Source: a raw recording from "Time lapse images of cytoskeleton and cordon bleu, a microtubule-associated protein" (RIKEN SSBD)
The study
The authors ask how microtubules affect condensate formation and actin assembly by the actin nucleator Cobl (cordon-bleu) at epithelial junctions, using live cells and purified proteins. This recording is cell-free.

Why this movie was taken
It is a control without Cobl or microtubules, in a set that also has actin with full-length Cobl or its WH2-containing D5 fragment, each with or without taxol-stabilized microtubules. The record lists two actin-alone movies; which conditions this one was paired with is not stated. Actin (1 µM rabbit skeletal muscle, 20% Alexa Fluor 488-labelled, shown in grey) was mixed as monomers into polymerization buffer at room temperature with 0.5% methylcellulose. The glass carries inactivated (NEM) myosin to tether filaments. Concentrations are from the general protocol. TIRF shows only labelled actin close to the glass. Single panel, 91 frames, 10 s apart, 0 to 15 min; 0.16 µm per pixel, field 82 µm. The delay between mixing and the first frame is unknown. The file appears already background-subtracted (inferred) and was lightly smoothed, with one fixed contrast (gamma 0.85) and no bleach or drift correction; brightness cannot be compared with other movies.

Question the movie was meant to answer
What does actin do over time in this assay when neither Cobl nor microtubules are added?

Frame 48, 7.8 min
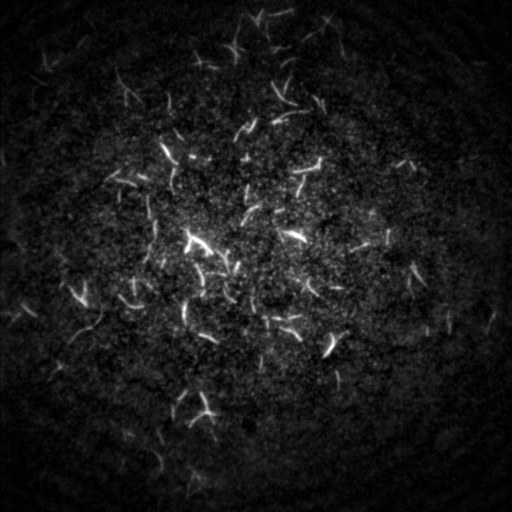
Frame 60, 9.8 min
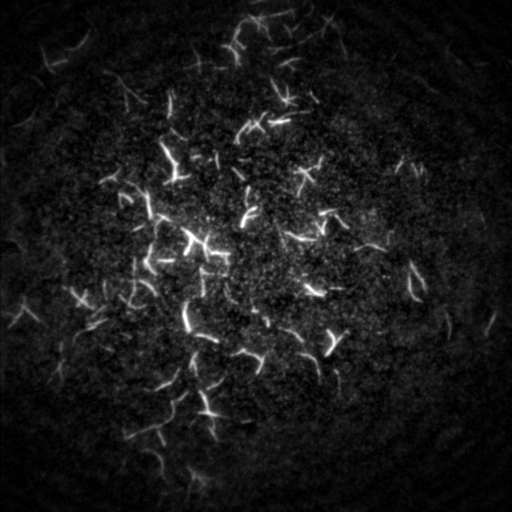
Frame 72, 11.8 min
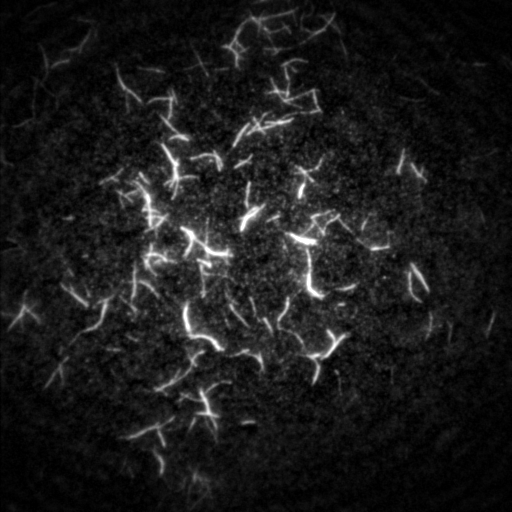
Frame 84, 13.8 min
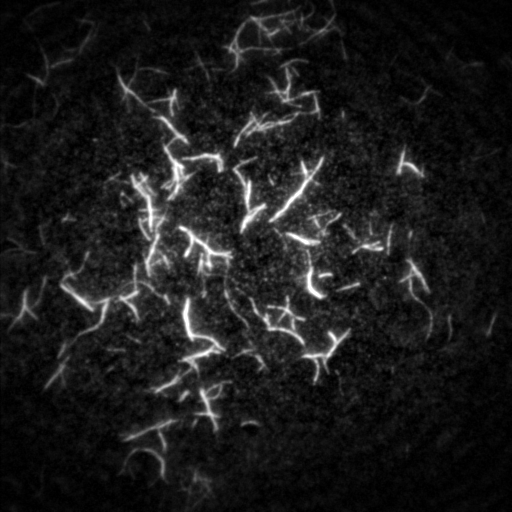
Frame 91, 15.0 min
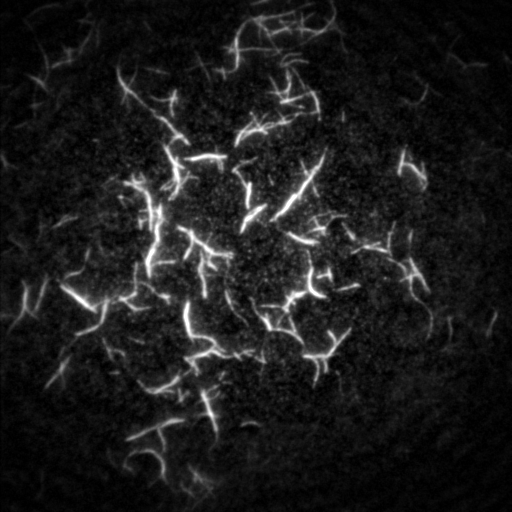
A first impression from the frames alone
Late-arriving actin filaments are still short. Frames: pieces first seen late are still about 1.5 to 5 µm long, such as the short rods beside the hook right of centre at 13.2 and 14.5 min, the small rods below centre at 12.8 min and the 4 to 5 µm span at 11.5 min. Arrivals at 5 to 7.5 min were also 2 to 5 µm. Established: a free barbed end at 1 µM should add roughly 1 to 2 µm per minute. Inference: if myosin only hindered held filaments and solution filaments grew freely from nuclei formed before 4 min, arrivals after 12 min should often exceed 8 µm. Short newcomers instead suggest slow or length-limited growth in solution (less active monomer, trace capping, falling monomer), nucleation that continues so arrivals are young, or selective delivery of short filaments because long ones diffuse slowly in methylcellulose. This bears on what the control measures and is not settled by tether hindrance alone.

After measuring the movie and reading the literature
Late-landing actin filaments stay short in controls
In two actin-only control movies, none of the 11 clear filament landings seen after 12 minutes was longer than about 5 µm, and most filaments followed on the glass lengthened more slowly than normal actin should, but why they are short was not tested.

The deciding tests cannot be run from these movies: bulk filament length, active actin concentration and tether density are unknown. What can be checked is what arrives on the glass.

A free barbed end at 1 µM should add about 1.5 to 2 µm per minute, so filaments nucleated early should arrive well over 8 µm long after 12 min. They do not. Checked by eye, 5 clear landings in this movie and 6 in the second control came after 12 min; 0 of 11 exceeded 8 µm, the longest being 5.2 µm. Automatic first-seen medians here were 2.2 µm at 4 to 6 min and 2.1 µm after 12 min, slope near zero.

Some measurements point the other way. Stricter thresholds give slopes up to 0.165 µm/min (CI to 0.29) and a few long late detections (1 of 30 and 3 of 31 here; 1 of 22 and 2 of 18 in the second control). The one I traced was an existing filament brightening; the others were not traced. Medians in the second control rise moderately. Slight lengthening is possible; 1 to 2 µm/min is not supported by any setting. Injected rods of 8 and 12 µm were mostly read at full length, and crowding costs long rods about a factor of two. Background subtraction could still hide filaments dimmer than those injected.

Most rods followed on the glass grew slowly: 36 of 45 here and 17 of 18 in the second control were below 1.0 µm/min, medians 0.34 and 0.22. The faster ones all contain a sudden step of at least 1 µm, mostly joining or extension in the gallery. Injected growth up to 1.5 µm/min was recovered. Fewer than half of newcomers could be followed, and loss of fast growers by merging was not tested in crowded areas.

Published NEM-myosin tethers leave growth near normal, and similar actin grew at about 2.2 µm/min elsewhere. Slow growth from little active monomer or blocked ends is therefore the likeliest single cause, at about 55%. Continuing nucleation and selective delivery of short filaments remain possible and untested. The reader's list of causes is thus narrowed, not resolved.

Three Cobl movies also show mostly short late arrivals, but with strict thresholds full-length Cobl lengthens late, so I claim this only for the two controls. The paper could not be read. The practical caution is that filament amount on this glass mixes landing with growth. Phalloidin-fixed bulk samples and a pyrene curve would decide.

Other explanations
1. Selective delivery of short filaments in 0.5% methylcellulose: about 20%. For: only arrivals are seen. Against: does not explain slow growth after landing. Could coexist.
2. Tether hindrance plus free growth in solution: about 10%. For: landed rods are slow; tether density unknown, and published NEM-myosin work reports occasional pauses. Against: late arrivals should then be long; 0 of 11 clear ones are. In ctrl2 a visibly pivoting rod stays about the same length for roughly 2.5 min, by eye, one case.
3. Only part of a longer filament lies in the lit layer: about 8%. For: some pieces extend over about 30 s, e.g. frame 70 at (285,304). Against: median gain in main is 0.09 µm at 30 s and 0.55 µm at 120 s. Tails that never enter the layer cannot be excluded.
4. Detection or processing: about 5%. Background subtraction, smoothing and gamma could hide faint long filaments; injected rods at 1.5 times local illumination were found in 80-97% of cases for L of 8 µm or more, but dimmer ones were not tried.
5. Bundles arriving as short stacks: not quantified. No significant trend in brightness per µm with arrival time in either control, though ctrl2 leans upward at one cut (rho 0.24, p 0.09) and brightness rises with length there (rho 0.31, p 0.03).

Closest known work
Nearest: PMC4375888 (opened, passages). Same: TIRF of actin tethered by NEM-myosin, 0.3 to 2 µM, with occasional barbed-end pauses. Differs: normal growth (kon 11 per µM per s), no late-arrival lengths. Left as new: only the measurement that late landings stay short and most followed rods grow slowly in this preparation.
PMC10216264 (opened). Same: 1 µM, 20% Alexa-labelled actin, TIRF up to 15 min. Differs: 35.9 nm/s (about 2.2 µm/min) in dilute buffer, slowest crowder 18.9 nm/s; biotin tether; no methylcellulose among the crowders.
PMC2443286 (opened, passages). Same: methylcellulose range; bundles above 0.2%. Differs: 9.5 µM actin, length set near 21 µm, no growth kinetics.
PMC4559358 (opened, keywords only, no match): Cobl regulation.
PMC6195624 (opened, passages): cingulin and microtubule TIRF, no actin growth seen in the passages read.

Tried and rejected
Low threshold over the whole field: many noise detections at the dim rim. Strict thresholds: the longest late detections in main, viewed, were mostly filaments already visible that crossed the threshold, so their positive slopes are partly artefact. Brightness per µm as a sign of bundles: no significant time trend. Growth by arrival epoch: main 0.33, 0.47, 0.41; ctrl2 0.06, 0.18, 0.34 µm/min, small n, so falling monomer is not shown and ctrl2 if anything rises. Arrival counts were not converted to a nucleation rate: crowding and landing are mixed in.

